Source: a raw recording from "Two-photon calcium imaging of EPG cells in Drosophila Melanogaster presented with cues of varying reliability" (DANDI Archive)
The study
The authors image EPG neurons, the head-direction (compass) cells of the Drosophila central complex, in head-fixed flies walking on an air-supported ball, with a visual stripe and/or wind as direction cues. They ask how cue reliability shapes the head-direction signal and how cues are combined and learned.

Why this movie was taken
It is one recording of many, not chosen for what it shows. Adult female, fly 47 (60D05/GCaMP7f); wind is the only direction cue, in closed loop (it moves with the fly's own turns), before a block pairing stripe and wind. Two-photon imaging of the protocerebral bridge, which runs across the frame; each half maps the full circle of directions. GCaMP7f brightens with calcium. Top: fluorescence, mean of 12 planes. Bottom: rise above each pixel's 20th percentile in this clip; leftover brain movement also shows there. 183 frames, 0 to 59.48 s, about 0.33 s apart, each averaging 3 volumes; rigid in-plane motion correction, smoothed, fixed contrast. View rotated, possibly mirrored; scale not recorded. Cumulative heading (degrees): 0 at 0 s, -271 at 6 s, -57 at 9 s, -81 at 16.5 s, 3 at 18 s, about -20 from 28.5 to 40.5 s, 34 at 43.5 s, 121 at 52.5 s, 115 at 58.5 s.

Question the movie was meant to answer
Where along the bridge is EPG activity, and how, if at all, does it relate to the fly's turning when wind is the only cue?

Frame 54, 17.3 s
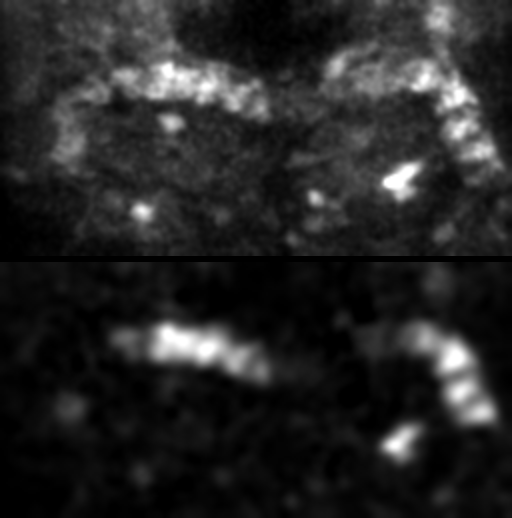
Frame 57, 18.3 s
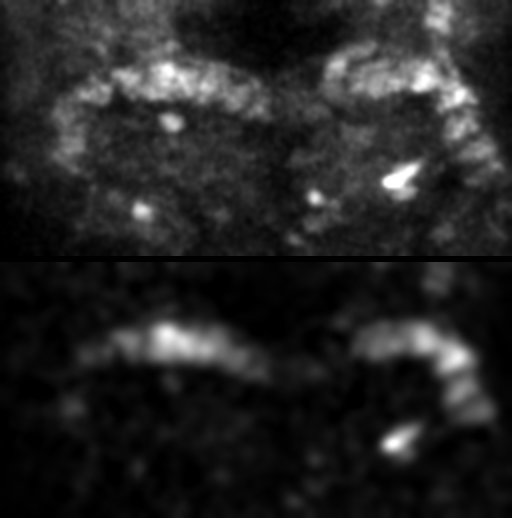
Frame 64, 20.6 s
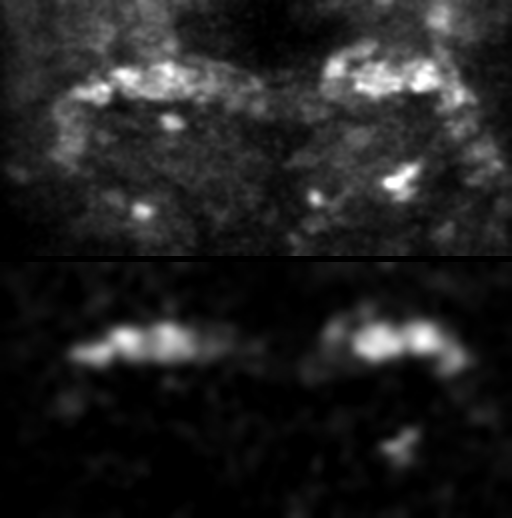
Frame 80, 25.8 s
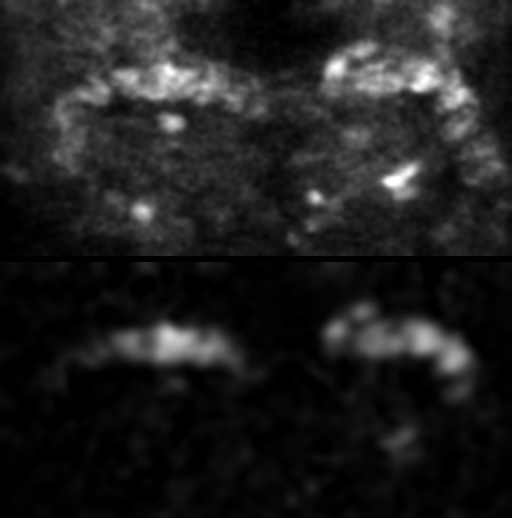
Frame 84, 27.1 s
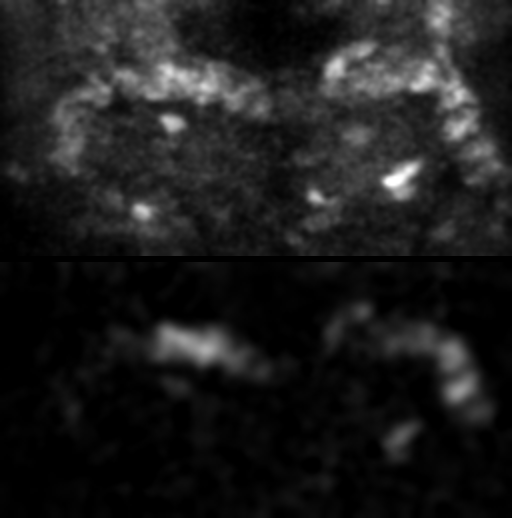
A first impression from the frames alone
The bump moves about one glomerulus with almost no net turn, stays displaced for about five seconds, then steps back. Seen: from 18.3 to 20.6 s both peaks shift together in the positive-turn direction while heading stays at 3, -3 and 5 degrees. They hold there to about 25.5 s. By 27.1 s they have returned by more than a glomerulus, with only about 11 degrees of turning. The matched shift in both halves makes brain movement or noise unlikely. Established: ring attractors can drift or overshoot, and sensory cues can pull them back. Inference: the bump overshot after the 84 degree turn and was later corrected, perhaps by wind. It could also have visited a second anchor, or followed brief turns missed by sparse heading samples.

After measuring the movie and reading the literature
Fly compass strays about 50°, then returns
Once in this recording, while a fly on a ball barely changed its recorded heading, the patch of activity marking direction in its brain moved by about 50 degrees, stayed there for roughly five seconds and moved back; the cause is untested, and it fits the known looseness of this compass.

The fly's compass neurons hold a patch of activity whose position should follow heading. What caused the excursion examined here could not be tested: full-rate yaw, wind-nozzle position and walking are not in the material. What can be tested is whether it happened.

It did, once. Decoding each half of the bridge separately puts the patch at 148° at 18.0-19.3 s, 198° at 20.6-25.2 s and 126° at 26.5-28.8 s, and all nine mask and baseline settings agree. Recorded heading meanwhile reads 3, -3, 5, 1, -1, -8, -19°. The offset from heading went from about 147° to about 200° and back to 150°. Without any decoder, the displaced pattern matches 42.5-44 s (r = 0.93), not the patterns just before or after (0.41, 0.10). Image shift was at most 0.3 px. One reference spot dimmed by 4.5% and recovered, so a slight depth change remains possible, though it would not easily move both halves together.

The first reader's overshoot is a poor description: the patch sat correctly for about a second after the 84° turn, then stepped at about 20.3 s. Both steps had the direction of small turns, but this does not generalise: of seven moves of 34° or more with 11° or less of turning, in four of five usable movies, only four did.

A complete excursion was found in none of five other movies; the same fly shows one half-reversed case. Moves above 20° occurred in 2 of 71 intervals with 0-1° of turning and 7 of 21 with 6-12°. This suggests that the compass strays mainly when the fly moves, but the contrast is largely between recordings: fly 33 supplies both still-interval exceptions, and one movie has none of four in the larger class.

The likeliest account, inferred, is ordinary: loose anchoring, self-motion error or noise, then return to the habitual offset. The displaced state lies inside the clip's own offset range of 119 to 221°. Against pure noise, published model diffusion gives only about 8-14° in the time of the outward move (my calculation). Slipping or attempted turns are the main rival. Whether wind restored the offset is unknown.

The source paper pools such mismatch as encoding accuracy and reports drift without air flow; the passages read do not describe this event. Turner-Evans and colleagues report drift and larger slow shifts in darkness. What is left as new is a single timed example with return under wind, in one fly.

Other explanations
1. Attempted or slipping turns, or a heading-tracking error, so the bump followed motion the ball did not record. For: both steps here (2 of 2) have the sign of small turns (+8, -11). Against: over all such steps only 4 of 7 do. Untestable here. About 20%.
2. Brief turns missed by sampling: a held turn is contradicted by samples 5, 1, -1 while the bump stayed out; about 3% as full explanation.
3. Wind nozzle lag or error: methods give about 0.4 s for a 120° shift, so a 5 s lag is unlikely; nozzle position unavailable. About 7%.
4. Metastable preferred positions or a second anchor. For: fast steps, plateau. Against: one event; the matching later pattern occurs when heading is more positive, as tracking predicts. About 7%.
5. Brain motion, depth change or decoding artefact. Against: matched halves, shift 0.3 px or less, 9 of 9 decoder settings, pattern correlations. For: 4.5% dip of one spot. About 3%.

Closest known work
Nearest: PMC5440168, Turner-Evans 2017 (opened by passages). EPG bump follows turns in darkness 'albeit with some drift', with 'larger, low frequency shifts' credited to Seelig and Jayaraman 2015. Same kind of mismatch; left as new is only one timed excursion with return under wind.
PMC12321575 (opened by passages): same dataset; pooled offset variability and drift without wind.
PMC9286743, Vafidis 2022 (opened by passages): fly ring-attractor model, quasi-continuous, diffusion 24.5-82 deg2/s; my calculation gives about 8-14° rms in 2.3 s, so a 50° step exceeds model diffusion alone, which counts against pure noise.
PMC10060160, Ajabi 2023 (opened by passages): mouse network drifts, and returns to baseline after brief exposure to a rotated cue; there the displacement is imposed.
PMC9729112 (search listing only, not opened).

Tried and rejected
Rejected: in-plane motion, saturation, repeated frames; choice of mask, baseline or decoder; time misalignment, since best lag is about 0 s in 0.3 s steps.
Projection and excerpting: the 12-plane mean cannot separate depth movement, but it would have to move both halves' patterns together into one seen again at 42.5-44 s; unlikely, not excluded. Averaging 3 volumes (0.33 s) can blur steps, not create a 5 s plateau. The 20th-percentile panel was not used for decoding. The clip was chosen for most turning of three stretches, so rates of such events are not representative.
Inconclusive: a cell-body-like spot is too slow to serve as a separate readout. Dark period 30-40 s not used. Heading sign in rec_15982010 is ambiguous. My first report missed three comparable steps (rec_15982016 at 46.5 s, rec_15981947 at 45 s, rec_15982011 at 39 s), now counted.

